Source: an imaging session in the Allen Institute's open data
# One familiar picture wakes a quiet VIP network in visual cortex

Most of 18 VIP interneurons in the primary visual cortex of one mouse spent an hour nearly silent, although the mouse ran for almost all of it. Eight well-known pictures were flashing on the screen. Six of them left the network at rest and a seventh stirred it weakly. One picture woke it, and did so in an unusual way. Its first flash did little. The response then grew as the picture repeated, and sometimes tipped into a burst that swept up half the cells or more.

The standard account says that familiar pictures suppress VIP cells and that gaps in the picture stream release them. That happened here too. But in this patch of cortex, average activity depended greatly on which familiar picture was showing, and hardly at all on whether the mouse was still doing its task.

## The circuit and the experiment

VIP cells, named for the vasoactive intestinal peptide they make, are inhibitory neurons that act largely on other inhibitory neurons. Their main targets are somatostatin cells, which inhibit the dendrites of excitatory pyramidal cells and also inhibit VIP cells in return. Active VIP cells can therefore lift a brake from the local cortex. Because the inhibition is mutual, a small advantage for either side can grow. Other work shows that VIP cells are recruited by locomotion and favour weak, low-contrast stimuli, whereas somatostatin cells favour strong ones (eLife 2020, PMC7591255). Only the VIP side of this circuit was recorded here.

The cells lay 175 micrometres deep, in layer 2/3 of a six-month-old female mouse. They carried the calcium indicator GCaMP6f and were imaged 31 times a second. Activity is given as the percentage rise in fluorescence above the resting level, and about 2% is the floor set by noise. For 17 of the cells that resting level is mostly background, so the percentages understate their true changes roughly eightfold. One exceptionally bright and active cell, called the grey-screen cell below, would swamp any average, so "the population" means the other 17.

The mouse was head-fixed on a running disc. A natural picture flashed for a quarter of a second every 0.75 seconds, with grey in between, and licking when the picture changed earned water. The mouse had seen these pictures in 51 earlier sessions. Omitted flashes, however, were new to it that day, and there were 197. Five minutes of grey screen preceded and followed the task, and ten showings of a 30-second film ended the session.

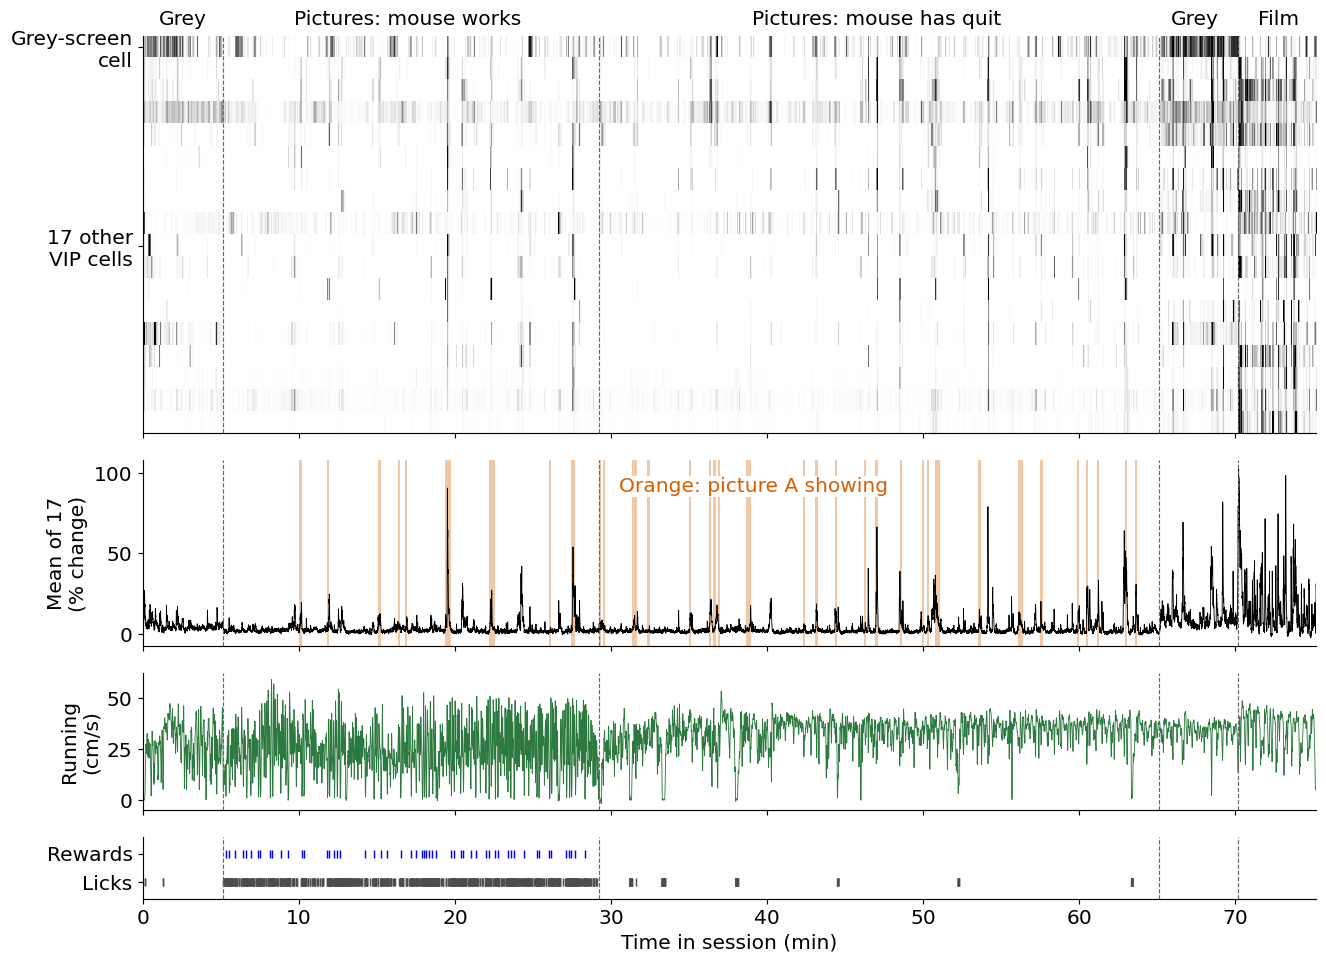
In the overview, each row at the top is one cell, darker when more active. For the first 24 minutes of the task the mouse worked, eagerly but imprecisely. It caught 50 of 67 changes, spoiled 204 trials by licking early, and licked at 4 of 9 sham changes. Then it abruptly quit. It answered none of the remaining 208 changes, but ran on at about 33 centimetres a second with a slowly widening pupil. This was a wide-awake animal that had stopped playing, and it let the same cells be seen with and without the task.

## 1. Most cells share one favourite picture

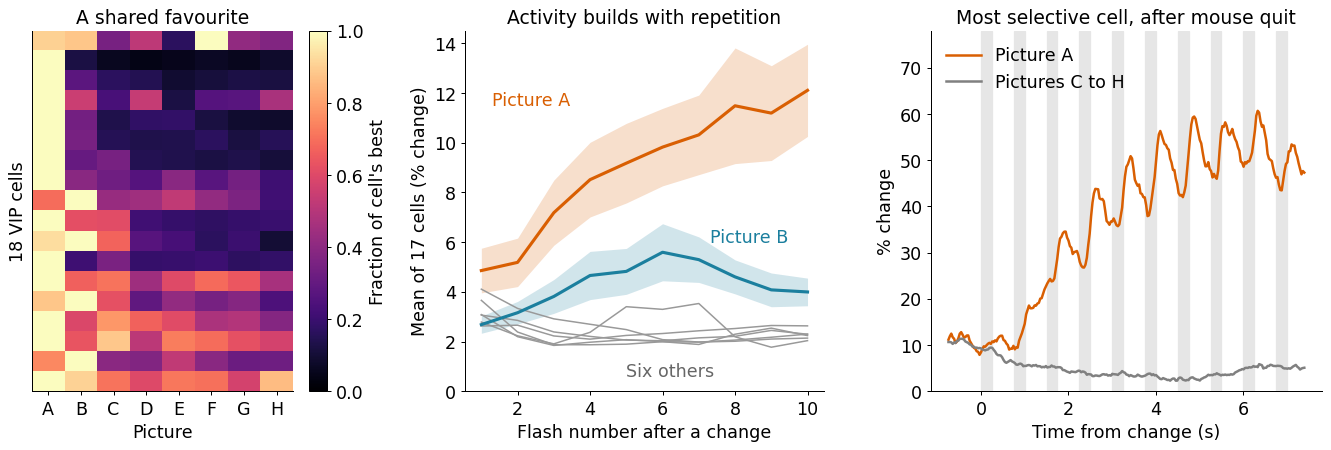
The pictures are lettered here by how strongly they drove the population. During repeats of picture A (number 62 in the Allen set), activity averaged 10.4%. Picture B (number 63) gave 4.6%, and the other six gave 2.1 to 3.0%. Sixteen of the 18 cells were reliably more active during A than during the rest. A was the best picture for 13 cells and B for four more. The most selective cell reached 45% for A and no more than 6% for anything else, but even without that cell the population reached 8.3%.

The preference needed no task. Picture A gave 9% while the mouse worked and 11% after it quit. In that later period, running speed was similar for A and the other pictures (31 against 33 centimetres a second), and pupil diameter differed by less than 1%. Glow from the surrounding tissue rose by only about one percentage point, and it is already subtracted from these values.

VIP cells thus behaved less like a set of separate feature detectors than like one pooled signal about the scene. They may all sample the same local pyramidal cells, or all escape the same inhibition. A reasonable guess is that picture A places little contrast on the part of the visual field that this patch serves, which would favour VIP cells over somatostatin cells. The pictures themselves were not available to check this. One hint suggests that position in the visual field matters. The response to A ranged from about 3 to 39% between runs of that picture, and it varied with the vertical position of the eye (rank correlation 0.51). Activity during the other pictures did not.

## 2. The response grows with repetition

Most visual neurons respond best to the first flash of a new picture and then adapt. This population did the reverse. Its activity rose from 4.9% on the first flash of A, about the level just before it, to 11.5% on the seventh to tenth, and it rose in 26 of 33 runs of that picture. Eight cells showed the rise individually. It persisted after the mouse quit, so it was not merely recovery from stopping to drink. Picture B produced a smaller build-up, and the six ineffective pictures produced none.

Calcium signals are slow, and equal responses can pile up into a staircase. Some of that occurs here, since activity took a little over a second to fall by two-thirds once A was replaced. But the steps themselves grew. In the most selective cell, the first flash added 3% and each of the seventh to tenth added about 15%. Each step also came late. Fluorescence began rising about 0.2 seconds after the picture appeared and peaked at 0.32 seconds, when the screen was grey again.

A late, growing response suggests a balance that shifts inside the cortex. If each flash recruits both excitation and inhibition, and the inhibition tires faster, VIP cells will gain ground with every repeat and then suppress their rivals further. This mechanism is a guess, and the indicator may exaggerate the growth, because it responds disproportionately to faster firing. There is a precedent for the effect, in that VIP cells in visual cortex grow more responsive during ten seconds of continuous stimulation (Nature Communications 2022, PMC8873261). Here the growth bridged half-second blanks and depended on the picture.

## 3. Long silences are broken by collective bursts

The typical cell was clearly active, meaning more than 15% above rest, for only 2.6% of the task. For 87% of the hour, no more than two cells were active at once. Yet 43 times the whole population's average crossed that level in a distinct burst. A typical burst lasted 2.3 seconds at half its height and included nine cells. The largest included 16. Nine or more cells were active together for 1.7% of the task, a coincidence that almost never arose when the cells' records were slid out of register.

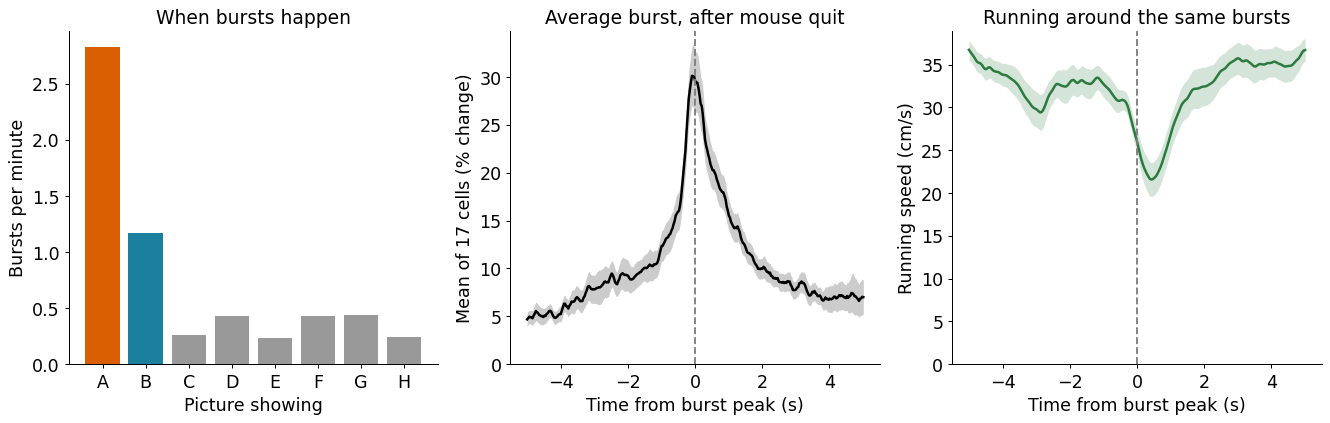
Picture A occupied 11% of the task but hosted 18 of the 43 bursts, and B hosted another ten. Bursts came 2.8 times a minute during A and 0.33 times a minute during the six ineffective pictures. Of the 15 bursts during those six, seven came just after an omitted flash, although such moments filled only about 8% of the time.

The stimulus set the odds of a burst without fixing its timing or size. Pairs of cells had a median correlation of 0.41 from flash to flash, and 0.39 remained once their average stimulus responses were discounted. Much of this came from the bursts, since away from them the correlation was 0.16. Cells more than 200 micrometres apart were about as well correlated as cells within 100. Bursts did not look like movements of the brain: they decayed over seconds, were nearly seven times larger in the cells than in the surrounding tissue, and usually left some cells untouched.

The pattern is what one would expect of a network sitting just below a threshold. Picture A, or a gap in the stream, would bring it closer, and a shared fluctuation would carry it over. Mutual inhibition with somatostatin cells could supply the amplification, though a strong common input from elsewhere would look much the same.

## 4. Bursts go with braking, and sometimes with a lick

VIP cells are known for being active during running. In this mouse, running plainly was not enough, and speed explained almost none of the population's fluctuations during the task (correlation −0.05). Because the mouse rarely rested for long, this does not test the usual contrast between running and sitting still.

The link that did appear had the opposite sign. After the mouse quit, it slowed during 25 of 29 bursts, on average from 33 to 22 centimetres a second. Speed reached its low point 0.4 seconds after the burst peaked. Equally large sets of random moments gave average changes within 3 centimetres a second. Bursts with no omission just before them showed the same thing, in 17 of 20 cases. The link was one-sided, since only 17 of 207 marked slowdowns came with a burst.

While the mouse was working, it slowed in only 7 of 14 bursts, but that braking usually ended in licking. Six of the 14 burst peaks were followed within half a second by a bout of licks, where chance would give about one. Perhaps a burst accompanies a moment in which something catches the animal's attention and checks its stride. The rise in activity and the start of braking overlapped, and stopping may itself cut a burst short, so neither can be named the cause.

The great majority of licks had no such herald. Activity just before 154 flashes that drew a premature lick was indistinguishable from activity before 783 flashes that did not, and it did not separate hits from misses either. Water clearly activated none of the 18 cells. Population activity instead fell from 3.9% to 2.1% as the mouse stopped to drink, partly because some rewarded changes ended a run of picture A. This contrasts with the cortex-wide activation of VIP cells by reward during early learning of an auditory task (eLife 2022, PMC9683790). Here the reward was thoroughly familiar, and the halt in running could have hidden a small response.

## 5. The response to missing pictures develops over the hour

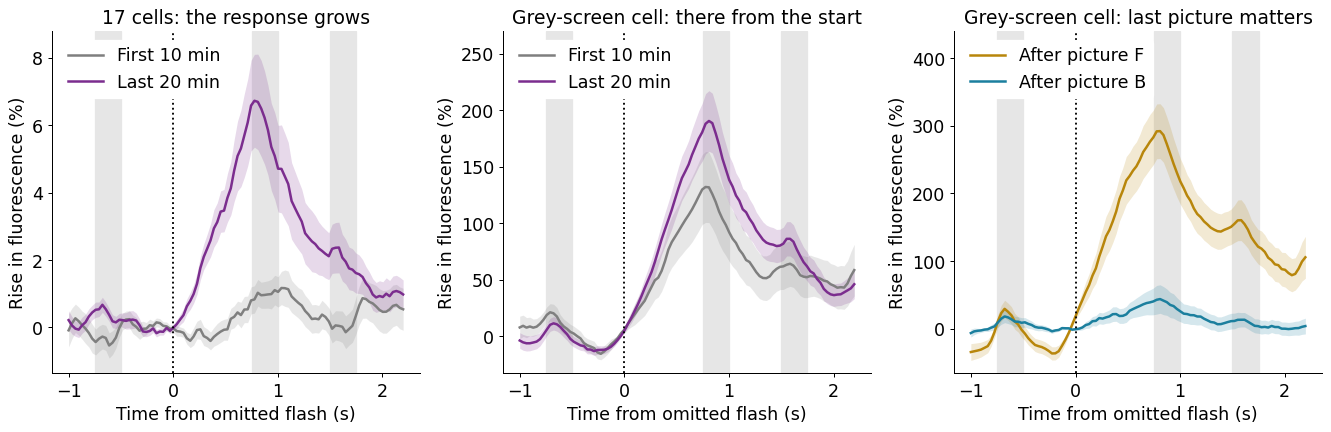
When a flash was omitted, 14 of the 18 cells increased their activity. The population climbed until the next picture arrived (grey bars in the figure) and then fell. This ramp is the known signature of VIP cells viewing familiar pictures (eLife 2020, PMC7043888). It was small and uneven here, averaging 3%, with a tenth of the omissions supplying half of the total.

A surprise signal should be largest for the first omissions an animal ever meets. Instead, the population response was 0.5% in the first ten minutes, 2.3% over the next thirty, and 5.5% in the last twenty. It grew both while the mouse worked and after it quit, with rank correlations against time of 0.37 and 0.34. The mouse itself was sensitive to the gaps while it worked. It almost never licked during one, but it licked at 70% of the pictures that followed one, against 16% of comparable ordinary repeats.

The focus evidently drifted during the hour, since some cells dimmed at rest and others doubled or tripled in brightness. That does not explain the growth, because six cells whose brightness held steady went from 1.0% to 5.7%. Arousal may contribute. The pupil widened by about a quarter, though almost entirely after the mouse quit, when the growth had already begun.

The growth need not be learning, because other responses rose too. Picture A gave about 8% over the first forty minutes and 15% in the last twenty. Activity on plain grey was 5.3% before the task and 11.7% after it. The simplest reading is that the cells became easier to excite as the session wore on, and that omissions, which at first barely moved them, showed the change most clearly.

## 6. One cell is driven by the blank screen

The grey-screen cell was the most active of the 18, though less extreme than its percentages suggest. It was ten times brighter at rest than the typical cell, and its percentages alone are undiluted by background. Its average level of 72% in the task rose to 445% during the final five minutes of grey. On the same footing, the typical cell went from 26 to 63%, and the grey-screen cell was clearly active for about a fifth of the task, twice as long as any other.

It ramped up in the ordinary gaps between pictures and was cut off by the next flash. Only two other cells had a sizeable ramp of this kind. When a flash was omitted, its ramp simply continued, adding 137% on average, about ten times the typical cell's rise on the same footing. Unlike the population response, this was present from the first minutes and showed no reliable trend.

The size of its omission response depended on the picture that had been repeating. The rise was 264% after picture F and only 36% after picture B, although the screen was the same grey in both cases. The pattern across the eight pictures held between the two halves of the task, with a correlation of 0.89.

This cell therefore carries a trace of the last picture into the blank. It may need no expectation to do so. A steady drive, knocked down by each picture and recovering at a rate that depends on that picture, would explain its ramps, its omission responses and its sustained activity on grey. Electrical recordings in this task have likewise suggested that ramps in visual cortex are after-effects of the preceding picture (Science Advances 2025, PMC12094227). Whether the cell belongs to a distinct VIP subtype is unknown.

## 7. A film recruits even the quietest cells

Two cells had no picture preference and no omission response. The quieter of them was drifting into focus during the task, but even in the last twenty minutes, when it was nearly at its brightest, it never exceeded 19%. On the task alone it would have been classed as unresponsive. During the film it reached 92% and was clearly active for 29% of the time.

All 18 cells were more active during the film than during the task. The population averaged 16.7%, against 3.6% in the task and 11.7% on the grey screen just before the film. Every cell repeated its time course across showings better than chance, with a median correlation of 0.39. Once again the cells shared a favourite: 13 of them peaked between 4.5 and 5.4 seconds into the clip. The first showing was the strongest for 16 cells, giving a population average of 41%, against 7 to 21% for the nine that followed.

The silence during the task was therefore a property of the stimulus and the state, and these cells had plenty in reserve. The strong first showing fits the known preference of VIP cells for novel pictures (PMC7043888), and contrasts with the build-up to the long-familiar picture A. Novelty cannot be isolated here, however, and the mouse may have seen the film on earlier days. The film also came last and brought motion and a larger pupil, and the mouse changed speed at consistent points in the clip.

## What this patch of cortex seems to do

Average population activity was 3.6% while the mouse worked and 3.6% after it quit. What was on the screen, and how long it had been there, mattered more. Most familiar pictures kept these VIP cells quiet, whereas one repeating picture, a lengthening blank or a film let them rise, often together. Even so, the picture stream explained only about a fifth of the population's variation from flash to flash, so it mainly set the odds of activity. If the cells act on somatostatin cells as they do elsewhere, the local pyramidal cells received their strongest disinhibition in rare episodes of a couple of seconds, concentrated on particular scenes. That consequence is an inference, and the evidence is 18 cells in one mouse on one day. A neighbouring patch, looking at another part of the same pictures, might well have a different favourite.

